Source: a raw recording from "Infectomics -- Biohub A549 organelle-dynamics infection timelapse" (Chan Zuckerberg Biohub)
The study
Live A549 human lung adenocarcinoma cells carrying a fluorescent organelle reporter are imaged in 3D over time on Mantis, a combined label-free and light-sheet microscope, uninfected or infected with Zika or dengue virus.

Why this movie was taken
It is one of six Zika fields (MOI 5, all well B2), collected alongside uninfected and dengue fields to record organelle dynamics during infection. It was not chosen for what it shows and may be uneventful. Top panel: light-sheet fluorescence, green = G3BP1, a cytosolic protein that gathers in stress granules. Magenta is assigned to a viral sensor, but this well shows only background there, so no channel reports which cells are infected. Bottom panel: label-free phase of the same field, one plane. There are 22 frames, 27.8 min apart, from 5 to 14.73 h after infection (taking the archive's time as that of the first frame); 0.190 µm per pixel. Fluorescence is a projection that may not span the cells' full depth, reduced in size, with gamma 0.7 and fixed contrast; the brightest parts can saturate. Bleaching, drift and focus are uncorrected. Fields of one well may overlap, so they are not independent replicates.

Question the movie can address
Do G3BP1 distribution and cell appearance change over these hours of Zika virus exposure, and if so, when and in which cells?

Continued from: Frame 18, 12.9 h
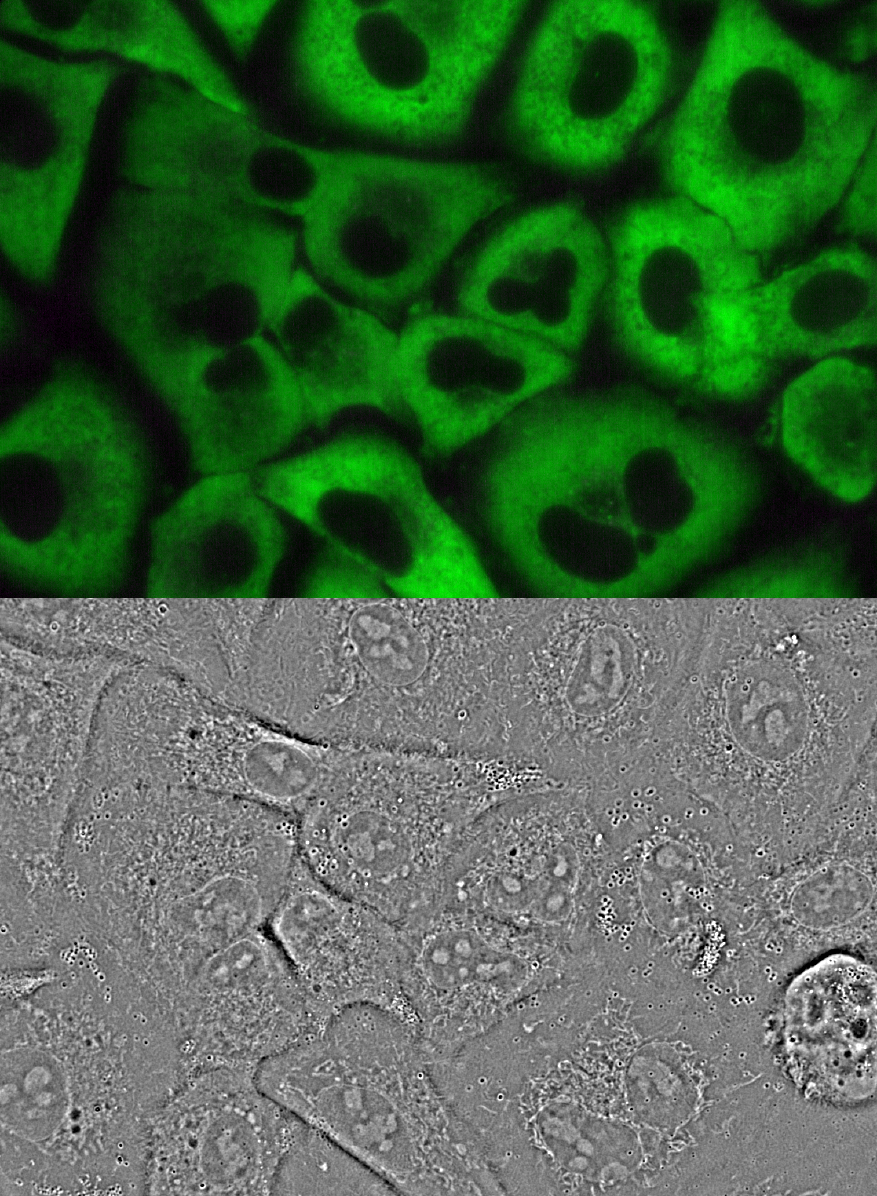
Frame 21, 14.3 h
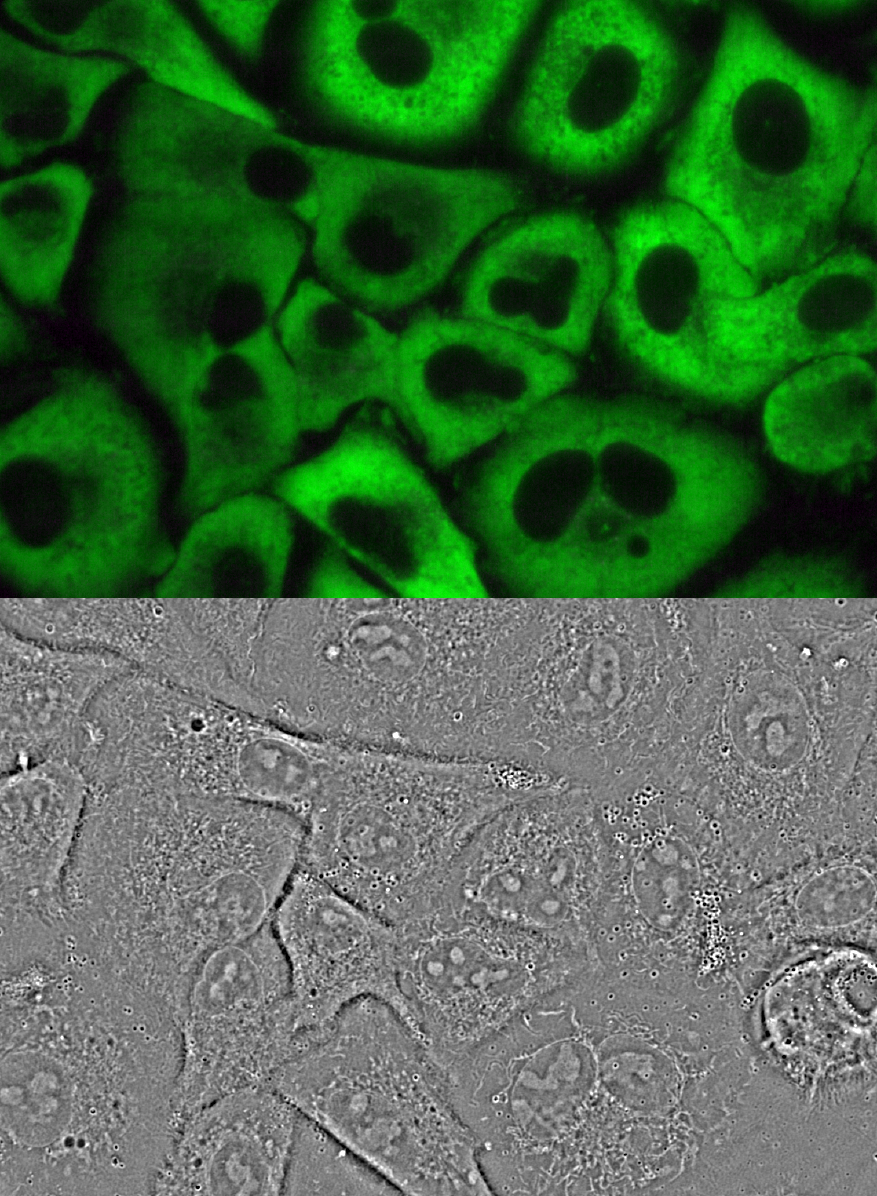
A second cell has divided normally during virus exposure. The cell at the left edge was flat at 12.9 h. By 13.3 h it had rounded up on retraction fibres, and its G3BP1 filled the nuclear space apart from faint bands, probably chromosomes. By 13.8 h it had split, and both daughters are now respreading with G3BP1-poor nuclei, although abscission is unproven.

In the binucleate cell, the nuclei have swung together and now touch, leaving the small void apart. The G3BP1 puncta stay in a G3BP1-poor zone beside them, where organelles crowd in phase. They probably lie near the centrosome and Golgi, whose membranes displace cytosol, so they look more like a local structure than a spreading stress response.

The notched nucleus is now a smooth oval, and the patch has broadened into cytoplasm continuous with the right-hand neighbour, strengthening the case for overlap over a viral factory. The right-edge cell has become rounder, with one large vacuole-like body, possibly from fusion. Elsewhere G3BP1 remains diffuse.

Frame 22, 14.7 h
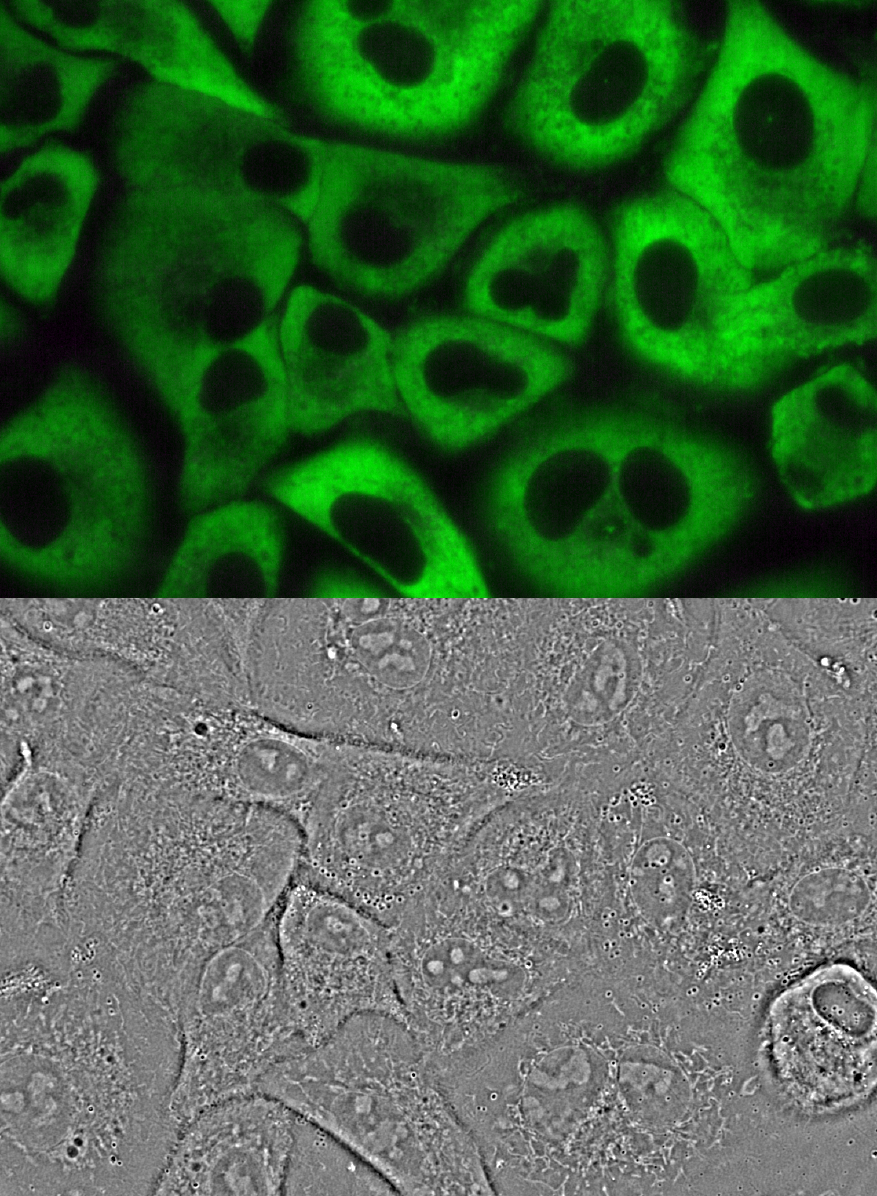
The right-edge cell is still changing shape: its smooth round body has become angular, and its G3BP1-poor void now matches a large, sharply bounded vacuole-like body in phase. It has turned angular several times since 6.4 h, so this probably reflects altered cortical tension or attachment and does not establish recovery. Retained G3BP1 argues against gross membrane rupture, but its fate remains open. The neighbour above has a rougher margin with small G3BP1-containing projections, probably ruffles or blebs.

In the binucleate cell, the two nuclei have moved slightly apart. The micronucleus-like void has shifted beside one nucleus and lost contrast. It was similarly faint at 10.6 h and then recovered, so it has more likely drifted out of focus than let G3BP1 in through a ruptured envelope. The central puncta persist without spreading.

The movie therefore ends without a field-wide granule response. Low infection, little stress or viral suppression of granules could each explain this, and the unmarked cells cannot separate them.

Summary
G3BP1 is an RNA-binding protein that stays dissolved in the cytosol while translation runs and condenses with stalled mRNA into stress granules. From 5 to 14.7 h after Zika exposure it stayed largely diffuse and excluded from interphase nuclei.

The cell cycle drove the clearest changes, as G3BP1 entered the nuclear space when envelopes broke down and left as they re-formed. The top cell was finishing division at 5.0 h and became two, possibly three, daughters by 5.5 h; one then joined the third cell at the field edge by 7.3 h. The large lower cell rounded up at 5.5 h and looked divided by 6.9 h, but its daughters had fused into one binucleate cell by 8.2 h. A dim-island cell rounded by 10.1 h and divided by 10.6 h, and a left-edge cell rounded by 13.3 h and split by 13.8 h; abscission was not proven in either.

One nucleus was notched beside a G3BP1-rich patch at 10.1 h, most deeply at 11.0 h, then smooth again by 13.3 h. The right-edge cell stayed mostly rounded and became vacuolated, its fate unresolved.

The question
The movie answers it partly. G3BP1 distribution shows no field-wide change: cytoplasm is diffuse at 5.0, 10.1 and 14.7 h. The exceptions are local: a few early puncta in the large lower cell (5.0 h, some possibly autofluorescent), sparse puncta beside and then between its two nuclei from 7.3 h, and the patch beside the notched nucleus from 7.8 h. The patch is about as bright as the two cells' cytoplasm added together, so it is probably a neighbour overlapping.

Appearance changes in individual cells, mainly through division, with vacuolation prominent only in the right-edge cell (clear at 10.1, 11.9 and 14.7 h). Two uninfected fields from the same experiment also contain dividing and multinucleate cells, and one has cells with persistent juxtanuclear G3BP1 spots, so none of these needs the virus. No cell is marked as infected, so the movie cannot separate low infection, little stress and viral granule suppression. In another study only about 10% of Zika-infected Huh7 cells held granules, marked by TIA-1, at 24 h (PMC6613768), so their absence here is weak evidence against infection. Brief granules between frames could be missed.

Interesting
1. Cytokinesis failed in one cell (5.5–8.2 h), leaving two nuclei and a small micronucleus-like void, and probably also between the left top daughter and its edge neighbour (6.4–7.3 h). I am fairly sure of the first fusion, less so of the second, of a tripolar division at the top, or of trapped chromatin as a cause. A histone and membrane reporter would test this; comparing failure rates with uninfected wells, with viral staining afterwards, would test a link to Zika.

2. Lobed nuclei seem to consolidate. The central pair's voids, separate at 6.4 h, touched or joined by 10.1 h and stayed joined, though the upper one remained lobed; the top daughters' lobed nuclei also smoothed. At 5.9 h the left top daughter's nucleus already had one oval outline in phase while its G3BP1 void was two-lobed, so void shape partly depends on imaging depth, and confidence is low to moderate. Lamin and DNA labels in full 3D would decide.

3. The right-edge cell survived mostly rounded for nearly ten hours, while its vacuole-like bodies grew prominent, fluctuated and ended as one large body. Its soft, dim G3BP1 centre may be an out-of-focus nucleus, so mitotic arrest is unproven. Slow death or ER-derived vacuolation, reported in Zika-infected cells (PMC6971992), remain possible. The vacuolation is clear, its cause unknown. ER and lysosome markers, a death dye and viral antigen staining would help.

